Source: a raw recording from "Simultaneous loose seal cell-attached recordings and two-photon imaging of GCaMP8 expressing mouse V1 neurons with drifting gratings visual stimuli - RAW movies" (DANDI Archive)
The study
Two-photon imaging is combined with loose-seal, cell-attached recording of one neuron per field in mouse primary visual cortex, to test how quickly and reliably jGCaMP8 and other calcium sensors report action potentials.

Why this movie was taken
It is one of many recordings collected across sensors, mice and cells, and was not chosen for what it shows. A male Bl/6 mouse, lightly anaesthetised, expresses jGCaMP8f by AAV (synapsin promoter; brighter when calcium rises) in layer 2/3 cell bodies and neuropil, about 100 µm deep. Top panel: fluorescence. Bottom panel: dF/F against each pixel's 25th percentile in the clip, black -9.1% to white +68.2%. The pipette-recorded putative pyramidal neuron is about 45% from the left and 54% from the top of each panel; its electrical trace is not shown. Pixels 0.42 µm. Clip 0-32.8 s, 201 frames, each averaging 20 raw frames taken at 122 Hz (about 0.16 s), so faster changes are blurred. Smoothed; no motion or bleaching correction. Full-field gratings to the opposite eye (0.05 cycles/degree, 1 Hz): 180° 1.8-3.8 and 5.8-7.8 s; 90° 9.8-11.8; 360° 13.8-15.8 and 17.8-19.8; 135° 21.8-23.8 and 25.8-27.8; 45° 29.8-31.8. The view may be rotated or mirrored.

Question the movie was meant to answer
Does fluorescence change in the recorded neuron, other cell bodies or neuropil, when and where, and does any change relate to the gratings or to the recorded neuron's firing?

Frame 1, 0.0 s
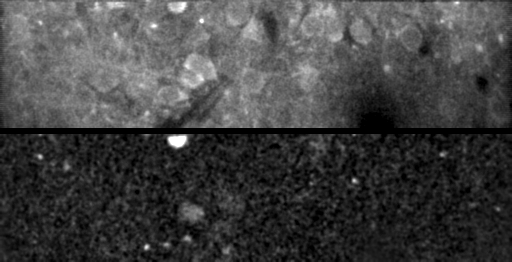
Layer 2/3 neurons of mouse visual cortex are active before any grating appears. The cell body cut by the edge of the field already exceeds the top of the dF/F scale, and the lower of two adjoining bright somata left of the recorded neuron is moderately raised. A few isolated puncta, probably boutons or bits of dendrite, are also raised. With the first grating due at 1.8 s, this looks like ongoing spontaneous activity, though one frame cannot show whether calcium is rising or falling.

Spikes open voltage-gated calcium channels; calcium binds the calmodulin part of jGCaMP8f and brightens its GFP, then buffering and extrusion lower it again. Several somata appear as rings because sensor is largely excluded from the nucleus. Between them, neuropil of dendrites and axons gives a diffuse signal, broken by dark, probably vascular gaps. The dark diagonal band ending near the recorded neuron is probably the pipette or its shadow.

That neuron is dim, with no clear dF/F rise beyond faint local haze, so nothing here indicates a strong calcium load; without its electrical trace, silence cannot be concluded. The gratings will test whether it, its neighbours or the neuropil respond to particular drift directions, since many such neurons are known to be orientation-tuned.

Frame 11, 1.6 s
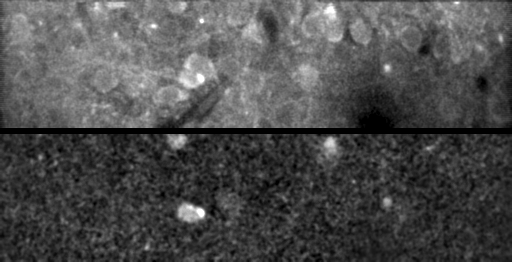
Spontaneous activity is rising and falling cell by cell, all before the first grating. The edge soma steps down from saturation, pauses near 0.8 s and reaches about a third of its starting signal by 1.5 s, then doubles again at 1.6 s, so a new bout of firing has begun. Because jGCaMP8f usually decays within a few hundred milliseconds of a spike, the long descent probably reflects continued, dwindling firing. The lower adjoining soma brightens at 0.8 s, relaxes, then brightens more strongly at 1.6 s, consistent with separate spike bursts. Its compact bright margin may be cytoplasm beside the nucleus or an overlying process.

The recorded neuron itself is active. Its cell body brightens to about 20% above its surroundings at 0.5 s and decays, then lifts again, by about 13%, from 1.2 to 1.5 s. The pipette record has three spikes at 0.3-0.4 s and two at 1.1-1.3 s, so each rise follows a small spike group, and since the surroundings are subtracted, neuropil contamination does not explain it.

An isolated punctum brightens from 1.5 s and a soma in the upper cluster at 1.6 s. Neuropil starts a small, diffuse climb from about 1.5 s, ahead of the grating, so whatever begins here is internally generated.

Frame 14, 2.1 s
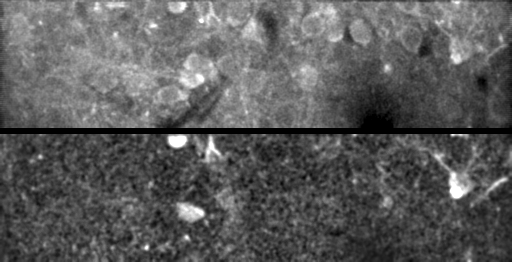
Activity spreads to new cells and through the neuropil just after the 180° grating starts at 1.8 s. The recorded neuron now gives its clearest signal: its whole cell-body outline brightens at 2.0 s, about 23% above its surroundings, and has lost about a third of that by 2.1 s. The pipette record has two spikes at 1.9 s, so this is a spike-driven rise. Whether the grating caused it is less clear, because the cell had fired similar groups twice before any stimulus.

A previously quiet soma near the right edge rises at 2.0 s and partly saturates by 2.1 s, along with its two dendrites. Calcium still climbing in both compartments suggests a spike burst, with action potentials probably propagating back into the dendrites. A neighbouring process and a branched one at the upper edge rise in parallel; their parent cells are unseen.

Diffuse neuropil signal reaches about 12% at 2.1 s, more than in quiet cell bodies, so it probably reflects widespread synaptic and axonal activity. Light anaesthesia is known to make V1 neuropil coherent across such distances, and gratings drive it (PMC5519560). Its climb began before onset, as did the edge soma's, so an ongoing network event fits at least as well as a visual onset response. The upper-cluster soma fades, and the isolated punctum peaks at 1.8 s.

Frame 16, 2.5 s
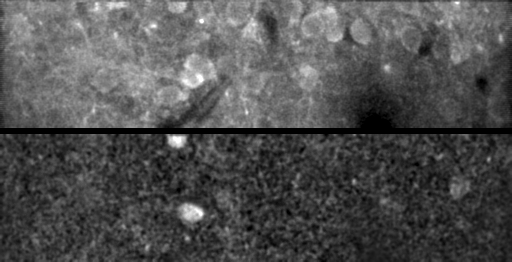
The neuron near the right edge is clearing its calcium while the 180° grating still runs. Both dendrites lose nearly all their signal by 2.3-2.5 s, whereas the cell body falls from saturation to a moderate level and is only faint by 2.5 s. Thin dendrites have more membrane per volume, so pumps can probably empty them sooner than the soma. The burst was therefore short. If it was driven by a preferred phase of the 1 Hz drift, it might recur near 3 s; an onset response or spontaneous burst need not.

The neighbouring process fades equally fast. The branched one at the upper edge lasts through 2.3 s and is gone at 2.5 s. The edge soma also begins to dim.

The lower adjoining soma stays strongly raised, through continued firing or slow clearance of a large load. The recorded neuron decays smoothly toward its surroundings without another rise, which fits the absence of further spikes in its pipette record. The diffuse neuropil signal falls from its 2.1 s peak to about 8% by 2.5 s, so the field-wide event is subsiding together with the cells it accompanied.

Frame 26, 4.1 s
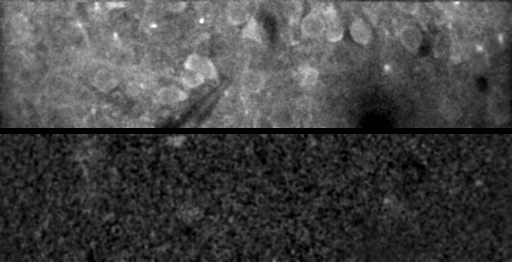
The two long-active neurons are returning to rest while the 180° grating is still drifting. The edge soma and the lower adjoining soma fall together from strong signals at 2.5 s to a weak residue by 3.6 s, in smooth steps without new peaks. This takes about a second, slow for jGCaMP8f after one spike, so either firing dwindled or a large calcium load from earlier bursts took time to buffer and extrude.

The neuron near the right edge is almost silent by 2.8 s and shows no second burst near 3 s, which weakens the idea of locking to the 1 Hz drift and leaves an onset response or a spontaneous burst.

The recorded neuron is back at its surroundings by 2.8 s and stays there; its pipette record has no spikes here. At 3.9 s, just after the grating ends at 3.8 s, a neuron far to the left near the upper edge brightens strongly for a single step, its tapered soma and process together, and an isolated punctum brightens with it. One cell responding once could be an off response or a spontaneous burst. Most somata do not join, and the modest neuropil signal, about 7% late in the grating, drops to under 3% by 4.1 s. The edge soma is already climbing again at 4.1 s, probably spontaneously.

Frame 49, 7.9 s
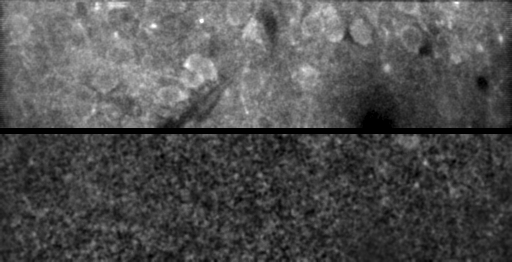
Two further neurons fire during the second 180° grating, after the edge soma has completed another bout that began in the gap. The edge soma climbs from 4.1 s to about 40% by 4.8-5.4 s, is falling by 5.6 s and is near rest by 6.6 s; since the grating began only at 5.8 s, this bout is spontaneous. The lower adjoining soma starts to rise by 5.4 s, peaks near 20% at 5.6-5.9 s and fades by about 7 s. The two overlap but peak apart, so shared network drive is possible, not shown.

At 6.2 s, 0.4 s into the grating, the far-left neuron that lit at 3.9 s saturates with fine processes around it and clears by about 6.7 s. At 7.4 s a neuron cut by the upper edge, on the right, brightens suddenly in its soma and descending dendrite. By 7.5 s the dendrite has faded more than the soma, and the weak soma signal at 7.9 s is the tail of this burst, not an off response. Either cell could be visually driven, but one trial cannot tell, and the far-left neuron also fired outside a grating.

The recorded neuron and the neuron near the right edge do not repeat their 2.0 s responses. No spikes are logged in the recorded cell, which argues against a reliable onset response. Neuropil shows no strong burst.

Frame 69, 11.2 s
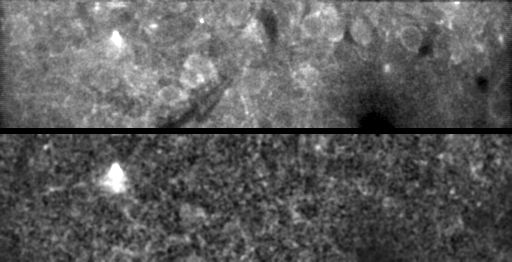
A neuron in the upper left loads heavily with calcium during the 90° grating, which began at 9.8 s, as part of a field-wide event. It had fired weakly at 8.5 s, brightest at its apex. From 10.5 s it climbs steadily and by 11.0 s the whole cell saturates, with branches beside and below it strongly raised at 10.8-11.0 s. The bright apex is therefore part of this neuron, perhaps the base of a dendrite. The build-up over about half a second suggests accumulating spikes in a burst.

The neuropil climbs in parallel, from about 5% at onset to 14% at 11.1 s, again more than quiet cell bodies. The two early, long-active somata and a soma at the lower edge lift at the same time. Such broad coactivation suggests shared drive, either visual or from an ongoing network state; neuropil signal is known to track local field potentials under anaesthesia (PMC9950142). Its slow build, peaking 1.3 s after onset, is not a sharp onset response.

Earlier, in the blank gap, the edge soma and the lower adjoining soma peak together at 8.7 s, about when the upper-left cell flickers and a punctum near the right edge brightens, so this joint event is spontaneous. The recorded neuron shows no clear rise, and no spikes are logged for it.

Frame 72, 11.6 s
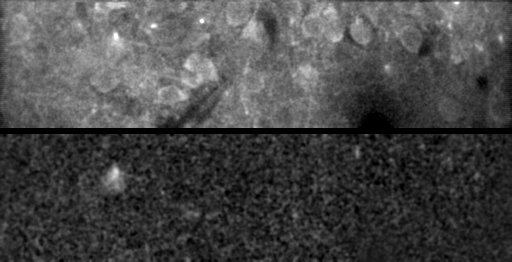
The neuron in the upper left has eased its strong firing and is clearing calcium while the 90° grating still drifts, and the wider network quiets with it. Its cell body leaves saturation from the base upward at 11.3 s, only the apex is near the top of the scale at 11.5 s, and by 11.6 s the whole cell is moderate. A fall this quick fits a burst ending shortly after 11.2 s and jGCaMP8f unloading as calcium is buffered and pumped out. The fine process beside it is faint at 11.3 s and lost by 11.5 s, as thin dendrites would be. The apex stays brightest, supporting its place in this neuron, probably as a thick dendrite base. Because the fall precedes grating offset at 11.8 s, strong firing was not sustained throughout, leaving tuning unresolved.

The diffuse neuropil signal drops from about 12% at 11.3 s to 4% at 11.6 s, and a soma at the lower edge that peaks at 11.3 s fades over the same steps. Cells and neuropil falling together suggest that a shared bout of network activity has ended, although the stimulus has not. The recorded neuron shows no clear rise.

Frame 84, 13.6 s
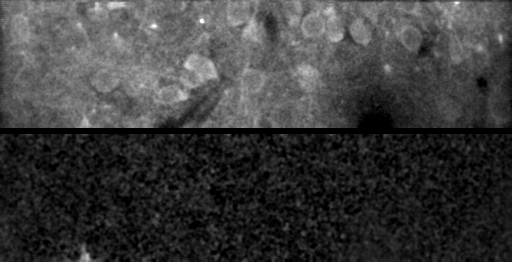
The neuron in the upper left fires once more as the 90° grating ends at 11.8 s, then clears, and the field settles into sparse, local activity. Its signal jumps back from 23% at 11.6 s to about 33% in the frame beginning at 11.8 s, drops by half at 12.0 s and is faint by 12.3 s. A fresh, brief spike group explains this better than slow extrusion; its start is too close to offset to say whether the grating's end caused it.

The pipette record has a single spike in the recorded neuron at 11.8 s, yet its cell body shows no resolvable rise. One spike in this dim cell is therefore below what these averaged frames detect, so absence of a rise does not prove silence.

At 13.0 s a short process above and right of the recorded neuron brightens strongly without any neighbouring soma and is gone by 13.1 s, when a long thin process nearby lights along its length. They are probably dendrites with local calcium entry or spikes from unseen cell bodies. At 13.6 s a tapered structure cut by the lower edge, on the left, rises. These events precede the 360° grating at 13.8 s, so they are probably spontaneous. Neither somata nor neuropil give a general off response; neuropil falls to its lowest level.

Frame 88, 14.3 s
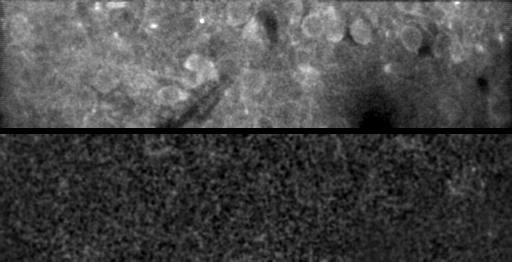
The network responds only weakly in the first half second of the 360° grating, which starts at 13.8 s. The tapered structure at the lower edge loses nearly all its signal by 13.8 s. That speed fits a thin process clearing a small, brief calcium load, and the rise had already ended as the grating began.

From 13.9 s the neuropil lifts slightly, reaching about 4% by 14.3 s from its lowest level. At 14.1 s the soma near the right edge, which burst at 2.0 s, brightens faintly, and by 14.3 s the soma cut by the upper edge on the right and a curved structure in the upper left join weakly. The rise follows onset by about 0.3 s in cells that had been quiet, so weak visual drive is a reasonable reading, though one trial with signals this small could also be a spontaneous fluctuation.

The recorded neuron shows no clear rise and no spikes are logged for it, and no soma produces a burst-sized signal. Grating onset therefore recruits few visible cells strongly here, although late or phase-dependent responses remain possible before 15.8 s.

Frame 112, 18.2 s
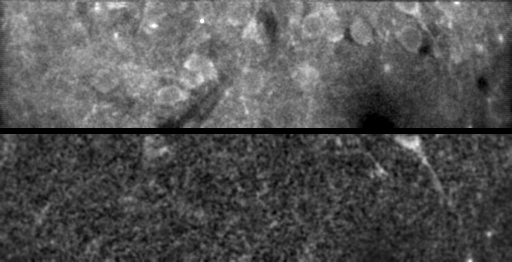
The neuron cut by the upper edge, on the right, fires in both 360° gratings, having also fired at 7.4 s in the second 180° one, which has the same orientation. After a weak lift from 14.4 s it gives a small burst at 15.1 s, then a much larger one at 15.6-15.9 s that saturates the soma and loads its descending dendrite, consistent with spikes invading it. By 16.2 s the dendrite is nearly empty while the soma remains raised; the soma nears baseline by 16.9 s. Relative to its own peak the dendrite falls faster, so this is more than a weaker signal reaching noise first.

The neuron near the right edge, which fired early in the first 180° grating, also brightens at 15.7-15.9 s. Two cells sharing a late response could mean common visual or network drive.

The upper-edge neuron rises again, less strongly, at 18.2 s, within 0.4 s of the 17.8 s onset. Its larger bursts have so far all fallen within gratings of one orientation, the best hint yet of a stimulus-related response, but latencies run from 0.4 to 1.8 s. Neuropil rises to about 8% at 18.0-18.2 s, and a structure in the upper left that lifted at 14.4 s lifts again. The recorded neuron shows no clear rise, and no spikes are logged.

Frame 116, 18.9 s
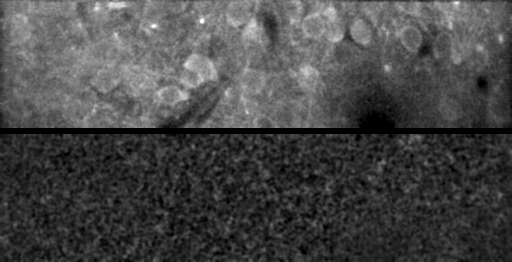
The neuron at the upper edge clears its calcium within about half a second while the second 360° grating keeps drifting, so its firing was a short burst and not a sustained response. Its dendrite falls to about a third of its peak by 18.5 s, when the soma is still above half. The soma is faint by 18.7 s and near baseline by 18.9 s. The dendrite again decays first, as expected where pumps act on a small volume, and the smooth, rapid fall leaves little room for further spikes. The burst's brevity neither supports nor excludes a visual drive; a repeat near 19.2 s would favour locking to the 1 Hz drift.

Neuropil stays raised at about 8% through 18.7 s and then drops to 3% at 18.9 s. It therefore outlasts the visible somatic bursts, as would diffuse synaptic and axonal activity from many cells outside the plane. The climb began just after grating onset and ended before offset, so a visual contribution is possible, but the response was not sustained. The fine processes and upper-left patch fade by 18.4 s, when a punctum near the right edge is briefly bright. By 18.9 s the field is almost uniformly quiet, including the recorded neuron.

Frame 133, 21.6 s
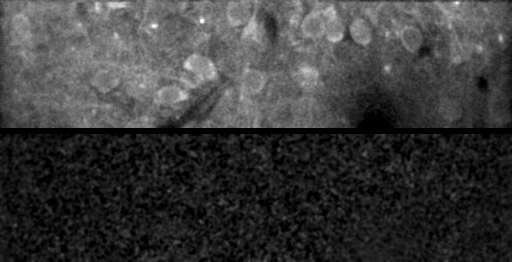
Different neurons fire brief, separate events late in the second 360° grating and in the gap after it, including the recorded one. At 19.3 s the neuron near the right edge rises again in its soma and dendrites, having now fired in both 360° gratings and the first 180° one. The soma cut by the upper edge lifts weakly at the same time, about 1.1 s after its 18.2 s signal. This faintly favours 1 Hz locking, but a thin process at the far lower left also rises and shared network drive would fit too. All are near baseline by 19.7 s.

At 20.3 s, after the grating has ended, a branched dendrite entering from the upper edge loads strongly along several branches and is empty by 20.7 s. It fires again, just as strongly, at 21.3 s. Such widespread calcium probably reflects back-propagating spikes from an unseen soma.

At 20.8 s the recorded neuron's cell body lifts about 8% above its surroundings, fading over the next two frames. Its pipette record has two spikes at that moment, so this is real firing without a stimulus, and the load is smaller than after its earlier groups. A ring-shaped soma to the right of the upper cluster lifts faintly with it. A short process left of the bright adjoining somata rises at 21.2 s. Neuropil shows no strong rise.

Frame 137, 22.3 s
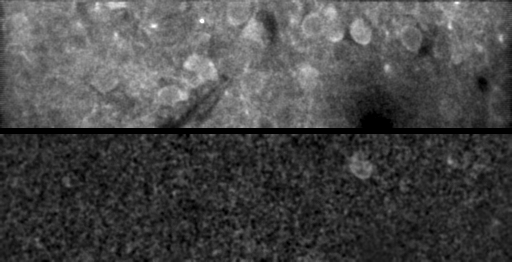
A soma in the upper cluster, the round cell at its right end, fires in two brief events just after the 135° grating starts at 21.8 s. Its cytoplasm brightens moderately at 22.0 s, falls by about half at 22.1 s, and brightens again at 22.3 s, while a dimmer centre fits sensor largely excluded from the nucleus. jGCaMP8f is fast enough to separate single spikes or short spike groups about 0.3 s apart, so two are likely. The timing fits an onset response, but one trial cannot separate this from coincidence.

The branched dendrite entering from the upper edge, which loaded strongly at 20.3 and 21.3 s, lights weakly a third time in the 21.8 s frame. Its lower branch fades first and all of it is gone by 22.1 s. Because its parent cell was already firing about once or twice a second before the grating began, this event is best read as part of a spontaneous run.

The recorded neuron shows no clear rise, and its pipette record has no spikes. Neuropil shows no strong general response.

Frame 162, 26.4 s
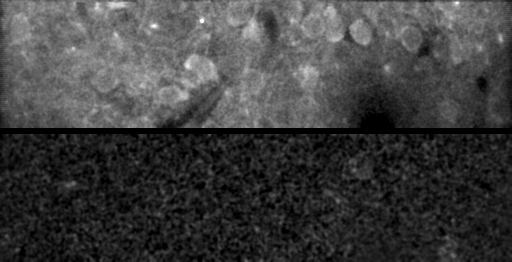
Several different cells take turns firing during and just after the first 135° grating. A beaded process near the upper right loads strongly at 22.6 s, with a thin continuation toward the right edge, fades by 23.1 s and loads again at 23.6 s. The two events are one second apart, the drift period, which hints at phase-locked drive, though two events could coincide by chance. Spikes invading a dendrite from an unseen soma would explain them; strong local input or an axon cannot be excluded.

At 23.4 s a soma cut by the lower edge, right of the recorded neuron, brightens as a clear ring and fades within about 0.3 s, consistent with a short burst. Another soma on the lower edge, left of the pipette band, peaks at 23.6 s and again, slightly higher, at 24.1 s, clearing by about 25 s. At 24.1 s, in the blank just after offset at 23.8 s, a ring-shaped soma right of the upper cluster and the lower adjoining soma also lift, so this second event could be an off response or spontaneous network activity.

The round soma at the right end of the upper cluster lifts faintly again at 26.4 s, 0.6 s into the second 135° grating. Firing early in both presentations favours stimulus drive, but the signals are small and latencies differ. The recorded neuron shows no clear rise.

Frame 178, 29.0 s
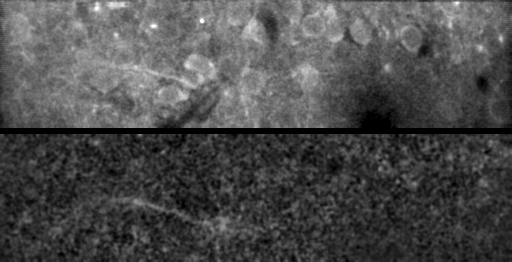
The round soma in the upper cluster completes its response to the second 135° grating, then the network goes quiet until separate structures activate in the blank gap. That soma strengthens at 26.6 s, to about 12%, and is at rest by 26.9 s, a brief transient as expected from one or a few spikes. Nothing repeats one drift cycle later. No soma or neuropil shows an off response at 28.2 s, 0.4 s after offset.

A dim soma just below the upper cluster lifts at 28.5 s, as a faint ring around a darker nucleus, and has faded by 29.0 s, again consistent with a few spikes.

At 29.0 s a long process left of the pipette tip brightens along its whole visible length, ending in a diffuse patch beside the pipette, just below the recorded neuron. Spikes invading a dendrite would probably do this. Neuropil begins a diffuse lift at the same time, to about 6%, so the process may be joining a wider network event. The recorded neuron itself shows no clear rise, and its pipette record has no spikes, so the process need not belong to it. These events precede the 45° grating and are probably spontaneous.

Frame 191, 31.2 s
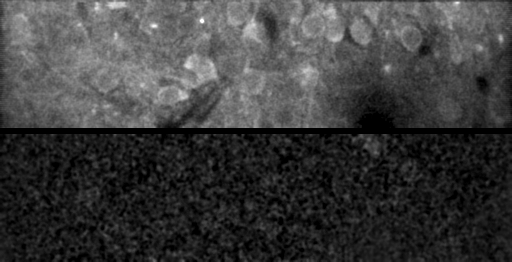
A ring-shaped soma to the right of the upper cluster fires in the blank gap, and a different neuron at the upper edge fires during the 45° grating. The ring-shaped cell, the one that lit at 20.8 and 24.1 s, rises from 29.2 s and peaks at 29.3 s, its cytoplasm bright around a dark nucleus, then decays by 29.7 s. All three of its rises fall outside gratings, so its firing looks spontaneous. It is a neighbour of the round soma that fired in both 135° gratings, so it does not weaken that cell's case. At 29.5 s a small structure at the far left, with a thin process, also brightens briefly.

During the grating, which begins at 29.8 s, a soma cut by the upper edge above the upper cluster lifts at 30.5 s and loads strongly with its descending dendrite at 30.7-30.8 s. It lies left of the neuron active in the 180° and 360° gratings and had shown no clear burst before. By 31.0 s the dendrite is empty while the soma keeps a weak signal, dendrite-first clearance after a short burst. A response to 45° is possible, but there was only one presentation.

Neuropil stays raised at 6-8% from 30.0 to 30.8 s and collapses at 31.0 s, before the grating ends, so a network bout that began in the gap overlaps the stimulus. The recorded neuron shows no clear rise.

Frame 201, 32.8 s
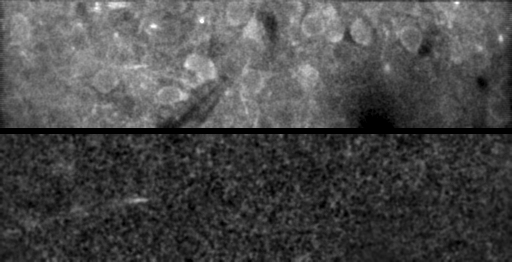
The network stays sparse through the end of the 45° grating and shows no general off response. The soma at the upper edge above the cluster finishes clearing by 31.5 s with no second burst. A punctum near the upper edge, probably a bouton or bit of dendrite, rises at 31.5 s, stays bright to 31.8 s and is empty by 32.0 s; one at about the same place flashes again at 32.6 s. Its first rise precedes the 31.8 s offset, so the offset did not cause it.

At 32.8 s, a second after the grating, a thin process left of the bright adjoining somata brightens strongly, with a fainter continuation toward the far left. It lies where a process lit at 21.2 s, so it is probably the same one. Spikes invading a dendrite or running along an axon could load it, probably spontaneously.

The recorded neuron shows no clear rise and no spikes are logged. Across the clip its optical rises at 0.5, 1.2-1.5, 2.0 and 20.8 s each follow two or three logged spikes, whereas its single spike at 11.8 s was not resolved. Five of its ten spikes precede any grating and two fall in a blank, so its firing shows no reliable link to the stimulus.

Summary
In these layer 2/3 neurons, spikes open calcium channels, jGCaMP8f brightens as calcium binds, and the signal falls as buffering and pumps clear the load. Firing was sparse and brief in most cells. A soma cut by the upper edge and one of two adjoining somata were active longest, from 0.0 to about 3.6 s, in bouts at 4.1-7 and 8.7 s, and weakly at 11.1 s. The recorded neuron brightened at 0.5, 1.2-1.5, 2.0 and 20.8 s. A neuron near the right edge rose at 2.1, 15.9 and 19.3 s, and a second upper-edge neuron, on the right, at 7.4, 15.1, 15.6-15.9 and 18.2 s. A far-left neuron fired at 3.9 and 6.2 s, and an upper-left one saturated at 11.0-11.3 s. In and beside the upper cluster, a round soma rose at 22.0, 22.3 and 26.6 s and a separate ring-shaped one at 20.8, 24.1 and 29.3 s. Neuropil rose across the field in bouts of about a second, to about 12% at 2.1 s, 14% at 11.1 s and 8% at 18.2 and 30.0 s.

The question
Fluorescence changes clearly in the recorded neuron, other cell bodies and neuropil. The recorded neuron's four rises each follow two or three spikes in the pipette record (0.3-0.4, 1.1-1.3, 1.9 and 20.8 s); its single spike at 11.8 s was not resolved. Five of its ten spikes precede any grating, two follow the 1.8 s onset without repeating in the second 180° grating, one falls at a grating's end and two in a blank, so its firing is not reliably stimulus-linked.

Some other cells hint at grating responses. The right-edge and right upper-edge neurons each gave their clear bursts in three of the four 180° or 360° gratings, which share an orientation, and the round soma rose in both 135° gratings. Latencies vary, trials are few and these cells were picked from many, so tuning is not proven. Neuropil rises overlap several gratings but are absent or weak in repeats, and some begin before onset (1.5 and 29.0 s). Other cells fire in blanks (4.8, 8.7, 20.3 and 29.3 s).

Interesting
Dendrites empty before their somata (2.5, 16.2, 18.5 and 31.0 s), even relative to their own peaks. A higher surface-to-volume ratio could let pumps clear calcium sooner, as in spines compared with dendrites (PMC2034355). I am confident of the order, less of the cause, since burst size, sensor saturation and partial focus also matter. Fast line scans with single evoked spikes would test it.

Neuropil bouts coincide with firing in several cells, most clearly at 2.1 and 11.1 s. Quiet cell bodies rise less than the neuropil around them, so brightness or focus changes alone do not explain it. Under anaesthesia neuropil tracks local field potentials (PMC9950142), and gratings also drive it (PMC5519560), so network state and vision may both contribute. Field-potential recording with many repeats would separate them.

Processes load strongly without a visible active soma (13.0, 20.3, 21.3, 23.6 and 32.8 s). Invading spikes from unseen cells are likeliest, but local dendritic calcium events or axonal firing are possible. I am sure of the brightening, not its origin. Sparse labelling with simultaneous soma and process imaging could decide.

